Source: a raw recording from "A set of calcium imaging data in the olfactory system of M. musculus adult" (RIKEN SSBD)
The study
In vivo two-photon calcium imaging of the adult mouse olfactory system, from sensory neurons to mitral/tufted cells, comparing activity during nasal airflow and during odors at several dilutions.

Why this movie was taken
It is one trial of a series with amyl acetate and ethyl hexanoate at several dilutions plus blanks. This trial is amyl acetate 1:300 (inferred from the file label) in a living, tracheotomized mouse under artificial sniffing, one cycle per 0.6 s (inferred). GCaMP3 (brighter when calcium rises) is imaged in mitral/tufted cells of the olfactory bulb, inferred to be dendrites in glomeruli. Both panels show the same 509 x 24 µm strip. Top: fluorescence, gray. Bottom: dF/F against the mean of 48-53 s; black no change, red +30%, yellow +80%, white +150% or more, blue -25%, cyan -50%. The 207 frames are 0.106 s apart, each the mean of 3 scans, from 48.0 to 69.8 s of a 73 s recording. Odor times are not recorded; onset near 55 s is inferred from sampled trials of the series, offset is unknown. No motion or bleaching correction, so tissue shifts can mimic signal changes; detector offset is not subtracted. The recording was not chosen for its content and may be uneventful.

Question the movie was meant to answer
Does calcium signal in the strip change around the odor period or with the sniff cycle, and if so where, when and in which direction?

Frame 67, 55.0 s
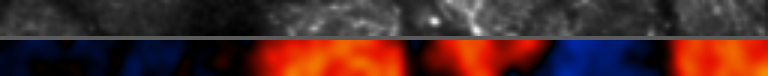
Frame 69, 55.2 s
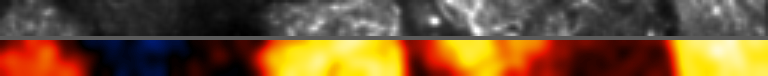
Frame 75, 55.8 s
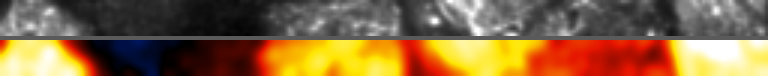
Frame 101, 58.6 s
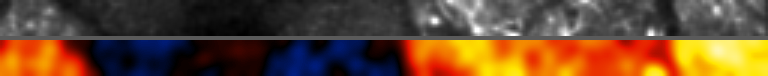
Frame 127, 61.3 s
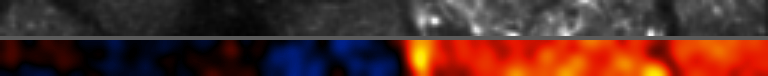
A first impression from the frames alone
Strong response shuts off within about two seconds during odor, leaving 13 s of low calcium without sniff rhythm. Seen: it jumps with the first responders at 55.0 s, peaks near 55.4 s, gains nothing from the second sniff, is almost at baseline by 56.7 s and stays below baseline to the end while neighbors are still driven. The notes measured loss of the resting sniff rhythm, the same brief response to ethyl hexanoate 1:100, and a response of about 6 s at 1:900, so stronger odor gives a shorter output. Inference: loss of both odor and airflow response suggests that the sensory axons fall silent (depolarization block, transduction adaptation or presynaptic inhibition), since purely postsynaptic inhibition would have to be unusually constant. Depolarization block of the tuft cells themselves is less likely because calcium is low.

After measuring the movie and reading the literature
Strong odor quickly silences one glomerulus
In one smell-processing unit of one mouse's brain, three of four odor trials gave a burst of one or two sniffs, after which the unit stopped following the breathing rhythm for about 10 s or more, probably past the end of the odor; why is untested.

The tests that would settle the cause, sensory axon or glutamate imaging and nerve stimulation during the silence, cannot be run on these movies. What follows separates what is seen from what is inferred.

A glomerulus joins sensory axons of one receptor type to mitral/tufted (M/T) tufts. Seen: the middle glomerulus follows each artificial sniff before odor (4.3% at 1.67 Hz). With amyl acetate 1:300 it reaches +197% at 55.41 s and is at zero near 57.0 s. It then sits at -9 to -16%, with the rhythm at noise level, while m2 and m3 keep theirs. This happens in 3 of 4 odor trials and 0 of 1 blank. Among 16 strong region-odor pairs, only these 3, all in this glomerulus, shut off within 2 s. Drift, bleaching, saturation, scan averaging and airflow failure do not explain it; part of the slow sink might be focus.

The claim needs narrowing. Amyl acetate 1:900 gives the same brief burst as 1:300; only ethyl hexanoate lengthens on dilution, to about 6 s at 1:900. Several glomeruli fall near 61 s, so odor probably ended then and most of the silence is post-odor. The rhythm returns at 67.4 s in amyl acetate 1:900 and 68.4 s in ethyl hexanoate 1:100, and not by 69.8 s in the other two odor trials.

Inferred: simultaneous loss of odor and airflow signals suggests that sensory neurons stopped firing. Glutamate imaging shows highly adapting release at high concentration and M/T suppression mirrored in glutamate; habituation after long exposure is peripheral. Measurements against a simple overdrive account: 7 of 16 strong responses keep their rhythm after odor, one weak response (+8%) loses it, and in three regions the weaker dilution silences while the stronger does not. Left2 loses rhythm during amyl acetate without any excitation. Circuit inhibition is therefore a serious rival, and a recent paper argues that adaptation alone cannot explain post-odor suppression. I put peripheral silencing at 0.55 for this glomerulus only, and inhibition of the M/T cells at 0.25. Depolarization block of the tufts is unlikely because calcium is low.

The nearest opened paper is PMC8059884; Lecoq et al. 2009, probably closer, could not be opened, nor could the likely source paper. What may be left as new is airflow blindness lasting several seconds beyond the odor, in one glomerulus of one mouse, one trial per condition.

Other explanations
1. Postsynaptic or lateral inhibition, or intrinsic M/T hyperpolarization, about 0.25. For: left2 loses rhythm during amyl acetate without being excited (ratios 0.38, 0.39) and the right region falls silent with only +8% excitation; long OFF suppression attributed to circuits is published. Against: must abolish the rhythm evenly for 10-13 s.
2. Presynaptic inhibition of sensory terminals, about 0.1. Would remove both signals; untested. Pharmacology against it in Lecoq et al. 2009 is recalled, not read.
3. Receptor antagonism or inverse agonism, about 0.05. Against here: excites by about 160-200% first. Could fit the unexcited suppressed regions.
4. Depolarization block of the M/T tuft, about 0.02: calcium is below rest.
5. Motion, focus, bleaching, absorption or airflow failure, about 0.03: see checks; neighbors and blank keep rhythm.

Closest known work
NEAREST OPENED: PMC8059884. Mouse glutamate imaging on M/T tufts under artificial inhalation: sustained responses at low concentration become highly adapting at 10x; sniff coherence falls with concentration, mainly for esters; M/T suppression follows reduced glutamate. Same kind of shut-off. Left as possibly new: loss of the airflow rhythm lasting several seconds past the odor (not found in the passages read).

PMC4585128, opened: 30 s odor reduces later glomerular odor responses for minutes while nerve stimulation still works, so adaptation is peripheral. Differs: long exposure, no airflow rhythm.

PMC13066794, opened: ON-responding glomeruli suppressed long after odor; argues that adaptation alone cannot explain it.

PMC6045664, opened: Ano2 limits sensory neuron firing, proposed through sodium-channel inactivation. Mechanism only.

PMC4672005, opened: M/T responses after the first sniff resemble lower concentration.

PMC6666444 (Lecoq et al. 2009), not open: cited in checks for strong or fast peripheral adaptation at high concentration. Probably the closest in print.

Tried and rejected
Dilution-dependent duration within amyl acetate: rejected. Silence as a general consequence of strong responses: tested and not kept, 9 of 16 strong pairs, with three reversed dilution pairs and one silent weak pair. Return time ordered by dilution: not kept. Shift, bleaching, saturation, duplicated frames, airflow failure: rejected. Free-floor exponential fits gave inconsistent floors, replaced by fixed-floor fits. Another dilution movie was not available.

